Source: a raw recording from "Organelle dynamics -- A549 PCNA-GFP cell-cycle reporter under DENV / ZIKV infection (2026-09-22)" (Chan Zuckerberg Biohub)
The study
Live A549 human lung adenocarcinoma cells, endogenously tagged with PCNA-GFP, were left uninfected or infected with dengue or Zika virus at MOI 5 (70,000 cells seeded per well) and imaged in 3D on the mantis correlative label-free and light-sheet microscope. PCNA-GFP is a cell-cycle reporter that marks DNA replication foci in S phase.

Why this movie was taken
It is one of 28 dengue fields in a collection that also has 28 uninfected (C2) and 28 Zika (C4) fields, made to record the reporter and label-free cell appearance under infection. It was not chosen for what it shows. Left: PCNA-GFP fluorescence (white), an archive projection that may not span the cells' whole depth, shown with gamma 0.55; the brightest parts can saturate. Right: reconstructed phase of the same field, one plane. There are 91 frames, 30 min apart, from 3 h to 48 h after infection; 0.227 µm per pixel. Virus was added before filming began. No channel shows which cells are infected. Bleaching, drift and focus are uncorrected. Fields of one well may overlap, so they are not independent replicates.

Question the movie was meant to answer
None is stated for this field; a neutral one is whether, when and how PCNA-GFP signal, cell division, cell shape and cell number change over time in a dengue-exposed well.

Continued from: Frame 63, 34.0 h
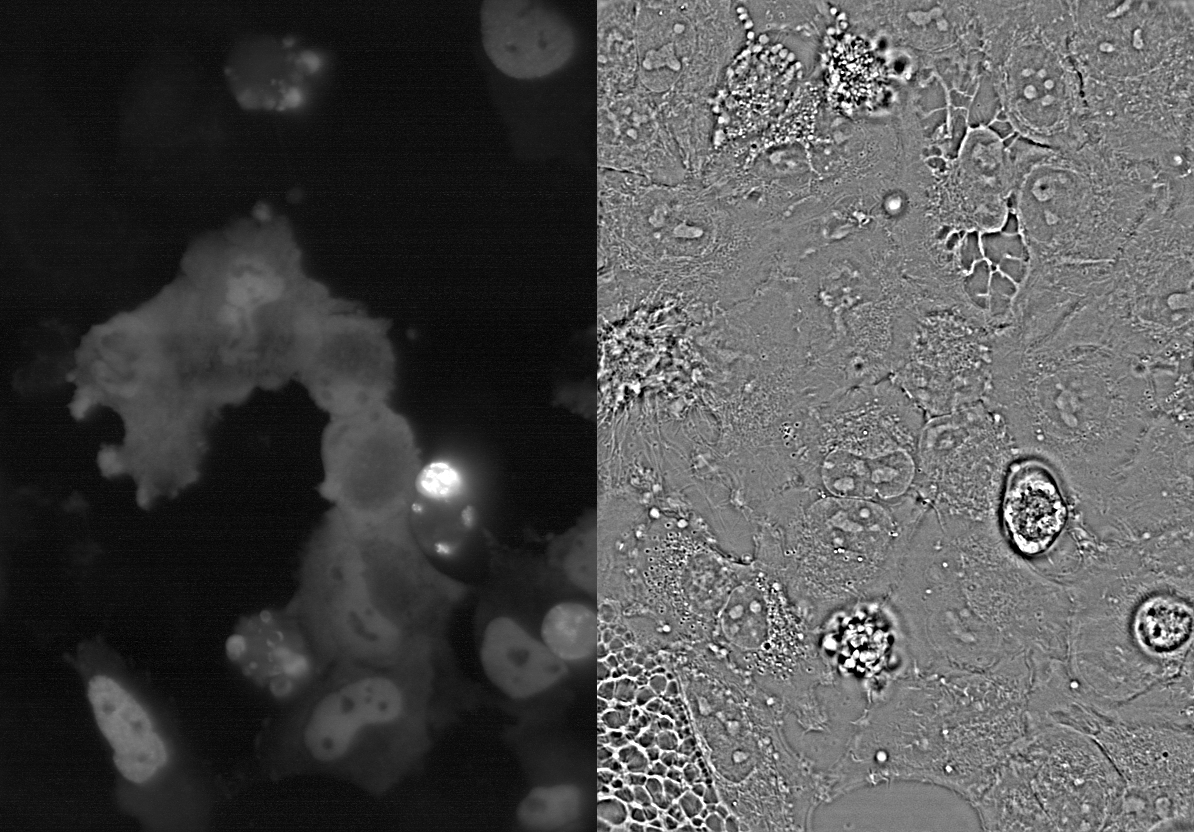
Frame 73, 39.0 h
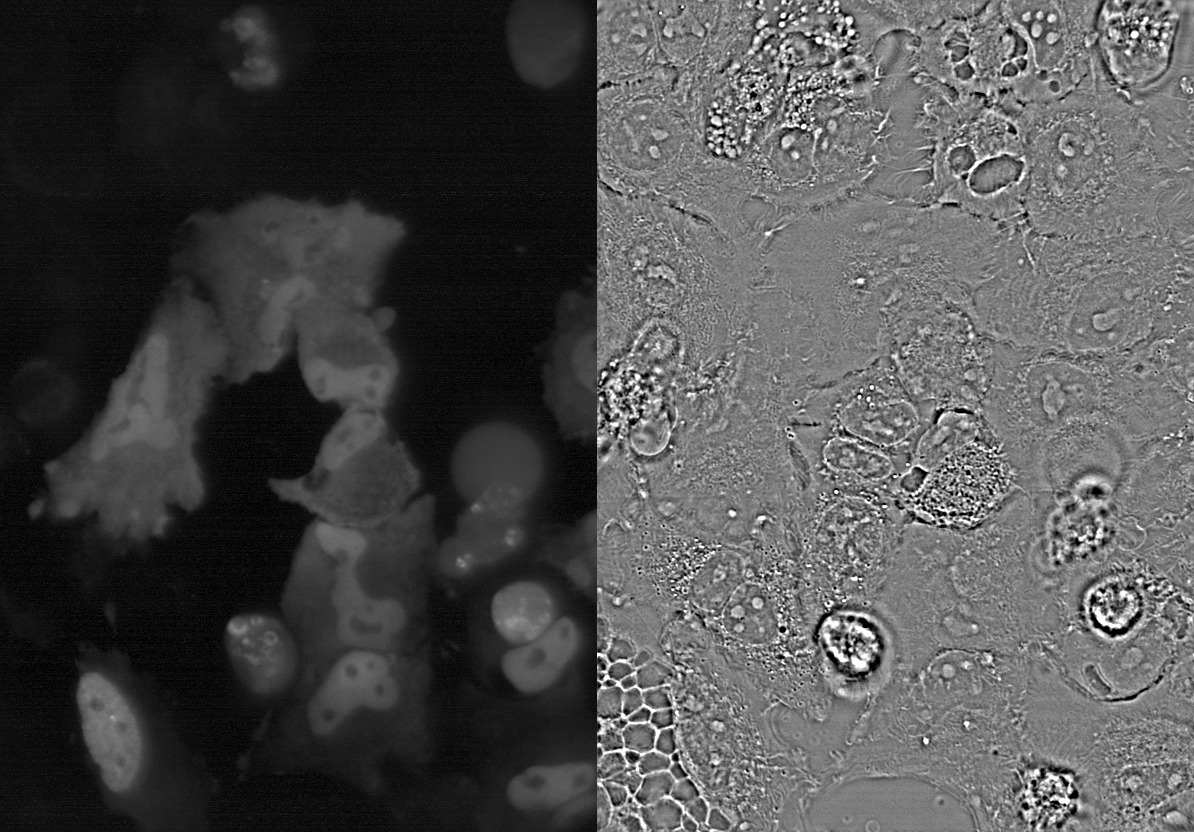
Death and division now proceed side by side. The upper-corner cell, intact at 34.0 h, blebbed and broke up its nuclear PCNA by 35.0 h, then its signal became dim and even. The lobed cell's bright pyknotic ball was replaced by a dim, smooth balloon by 36.5 h, which kept swelling. Its membrane has probably failed, as in secondary necrosis, letting PCNA dilute or leak.

Yet an unlabelled cell beside the newest daughters contracted by 36.5 h, showed a bright plate at 37.0 h, became two blebbing bodies by 37.5 h, and respread as two cells with clear nuclei by 39.0 h, so mitosis still works. It was one of the paired nuclei that emerged where the round unlabelled cell had flattened at 10 to 11 h; as its partner stayed flat, that cell had truly divided, about 28 h earlier. No reporter-positive cell visibly entered S phase or divided.

The newest daughters' nuclei now stand above their cytoplasm, as PCNA-rich crescents pressed aside by granular, PCNA-excluding cytoplasm. Flavivirus-remodelled ER gathers beside the nucleus in other cells, but crowded organelles could do the same. Honeycomb vacuoles have enlarged in the lower-edge cell and persist in the upper unlabelled one. In Zika-infected cells ER-derived vacuoles can precede paraptosis-like death [PMC6971992]; here the link is a guess.

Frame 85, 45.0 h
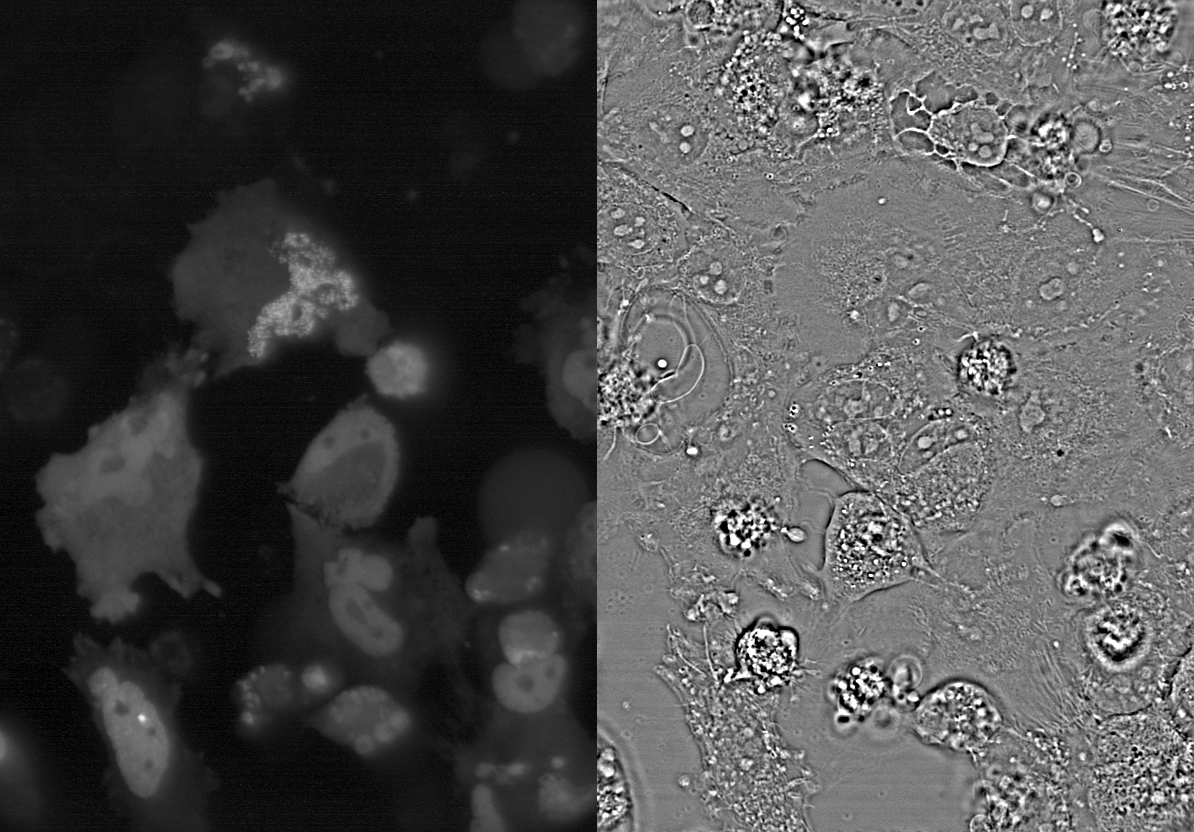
Replication resumes in one reporter-positive cell while its neighbours keep dying. Between 42.0 and 43.0 h, the broad upper cell's irregular, lobed nuclei filled with dense, fine PCNA foci, which persisted and brightened as the diffuse signal around them fell. Many origins firing fits best, about 13 h after this cell was born at 29.5 h. Virus- or stress-induced DNA damage could also load PCNA, but the cell remains spread without blebs, which argues against apoptosis. Mitosis also continues: an unlabelled cell at the field's edge contracted on retraction fibres at 40.0 h, was two joined bodies at 40.5 h, and gave two nuclei with nucleoli by 42.0 h.

Collapse is quick elsewhere. The honeycombed lower-edge cell condensed by 39.5 to 40.0 h. The smooth nucleus below the indented ones was intact at 39.0 h, but by 40.0 h its cell had shrunk into a granular mass with clumped PCNA. One of the newest daughters followed between 42.0 and 43.0 h, ending as a compact ball while its sister stayed spread. Several unlabelled cells also condensed. Apoptosis is likely for the reporter-positive pair, and late dengue toxicity is plausible but unproven.

The lowest elongated nucleus, undivided since it became smooth near 20.5 h, now holds one bright PCNA spot, perhaps a repair site, and bulges at one pole.

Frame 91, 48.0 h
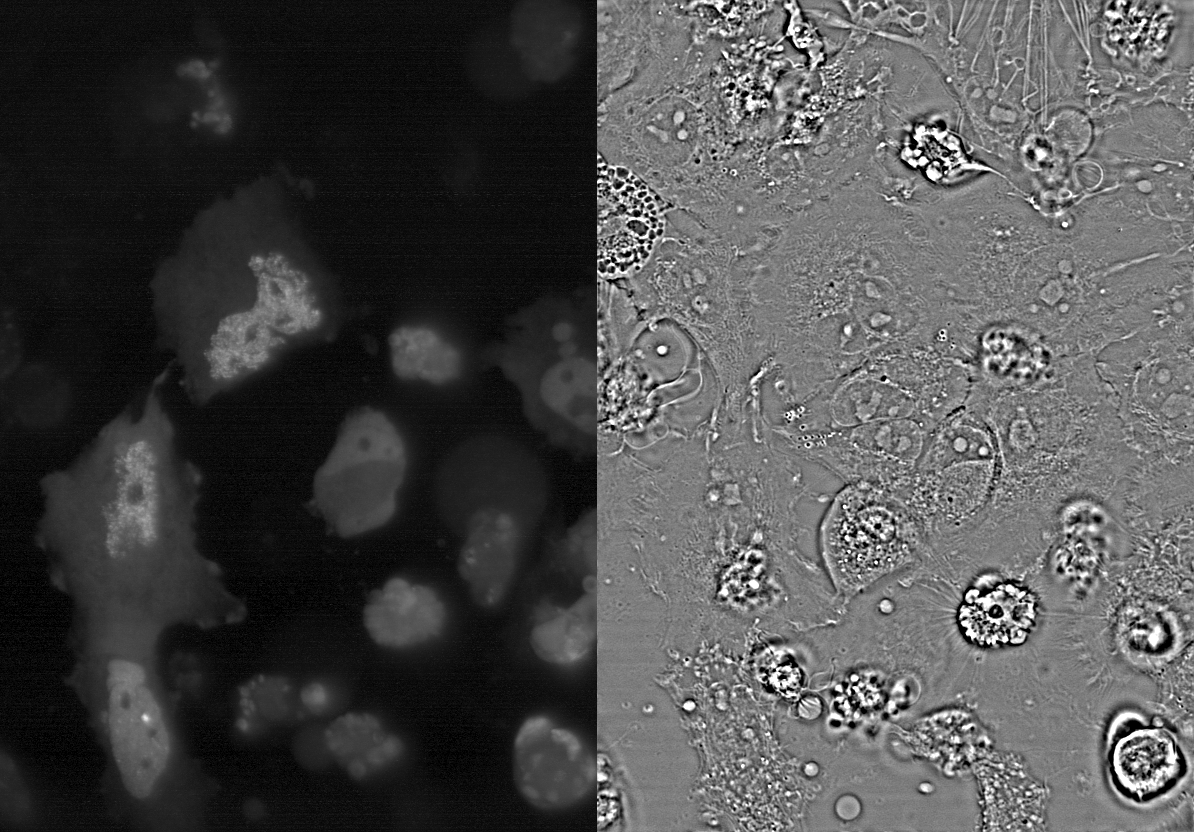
Replication and death continue in neighbouring cells to the end of filming. A second spread cell, left of centre, switched from diffuse PCNA to many nuclear foci between 46.0 and 46.5 h, and these were denser by 48.0 h. It is the sister of the upper cell, which has kept its fine foci for at least 5 h; born together at 29.5 h, they began loading PCNA about 13 and 17 h later. Sustained, widespread loading without collapse favours S phase, though DNA damage is not excluded.

The central cell with lobed nuclei was spread at 46.5 h, then shrank and blebbed by 47.0 h with nucleolar gaps still visible, and became a compact, clumped mass by 48.0 h. Nuclear PCNA outlasting contraction argues against mitosis and for apoptosis. Near the right edge, the smooth nucleus beside the old apoptotic remnant collapsed by 46.0 h, and a cell below it condensed by 46.5 h into a ball with bright PCNA fragments.

The upper unlabelled cell, honeycombed with vacuoles since about 28.5 h, condensed by 47.0 h, while another at the left edge is now packed with them. Zika can cause ER-derived vacuoles and death in other cells [PMC6971992]; that dengue does so here is a guess without infection markers.

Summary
PCNA-GFP follows the replication machinery: smooth in G1 and G2 nuclei, focal when clamps load in S phase, and cell-wide after envelope breakdown. These unsynchronised A549 cells first kept cycling. Foci appeared abruptly between 4 and 13.5 h, coarsened as replication moved into late domains, then vanished. In three elongated cells this took roughly 12.5 to 16.5 h, G2 then about 1 to 2.5 h, and mitosis about an hour; a fourth lost its foci after about 8.5 h and never divided. Reporter-positive cells divided at about 6.5 to 12 h and again at 21 to 29.5 h; daughters took hours to rebuild nuclear PCNA.

One clustered cell probably began apoptosis at 18.5 h. Honeycomb vacuoles appeared from 27 h. From 31.5 h death dominated: cells contracted and blebbed while PCNA stayed in condensing nuclear pieces, and some later swelled or dimmed. Unlabelled cells still divided at 36.5 to 39 h and at 40 to 42 h. Two spread sister cells gained widespread foci at 42 to 43 h and 46 to 46.5 h, probably entering S phase as neighbours died. By 48 h about a dozen cells were compact, granular masses.

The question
The movie answers it partly. PCNA changes are clear: foci at 10.0 and 23.0 h, redistribution at 10.5 to 11.0 and 28.5 to 29.0 h, and renewed foci at 43.0 and 48.0 h. Division is clear at 7.0, 10.0, 22.0, 29.5, 37.5 and 40.5 h; no reporter-positive cell visibly divided after 29.5 h. Shape changes from spread to shrunken or blebbed are clear at 32.0 to 34.0 h and 45.0 to 48.0 h, and vacuolation from 28.5 h on.

Cell number is not resolved: division, death and movement across the field's edge mix. For comparison, three uninfected fields, sampled at intervals, filled into nearly continuous sheets by 47.5 h with at most one compact mass each and no honeycomb cells, although some cells held small droplets. Two other dengue fields also accumulated compact masses, and one had honeycomb cells. This links late death and vacuolation with the exposed well, but fields of one well are not independent, only one well per condition was seen, and infected cells are unmarked.

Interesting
1. Elongated S-phase nuclei formed focus-free buds, and PCNA leaked into the cytoplasm at 19.5 and 27.0 h, yet both cells divided. This could be chromatin-poor herniation with partial envelope rupture. Confidence is moderate; lamin staining, an NLS reporter and BAF or cGAS recruitment would test it.

2. Cells that stalled had different fates. The lobed nucleus with side buds stayed smooth from 20.5 to 31.5 h, then its cell died undivided; the lowest elongated nucleus lost its foci by 20.5 h and was alive and undivided at 48 h, with a bright PCNA spot. Two sisters born at 7.0 h never formed foci and both broke up between 32.5 and 33.0 h. The delays and timing are fairly secure, their causes are not. Cyclin B1, p21 and γH2AX, with tracking of uninfected sister pairs, would help.

3. Honeycomb vacuoles from 27 h, and granular, PCNA-excluding cytoplasm that indented nuclei, could reflect viral remodelling or swelling of the ER. ER-derived vacuoles with paraptosis-like death are known for Zika [PMC6971992]. The shapes are clear, the viral link here is a guess. Staining for NS3, dsRNA and an ER marker would test it; adding EdU and γH2AX would show whether the late foci are normal S phase or damage-linked loading.

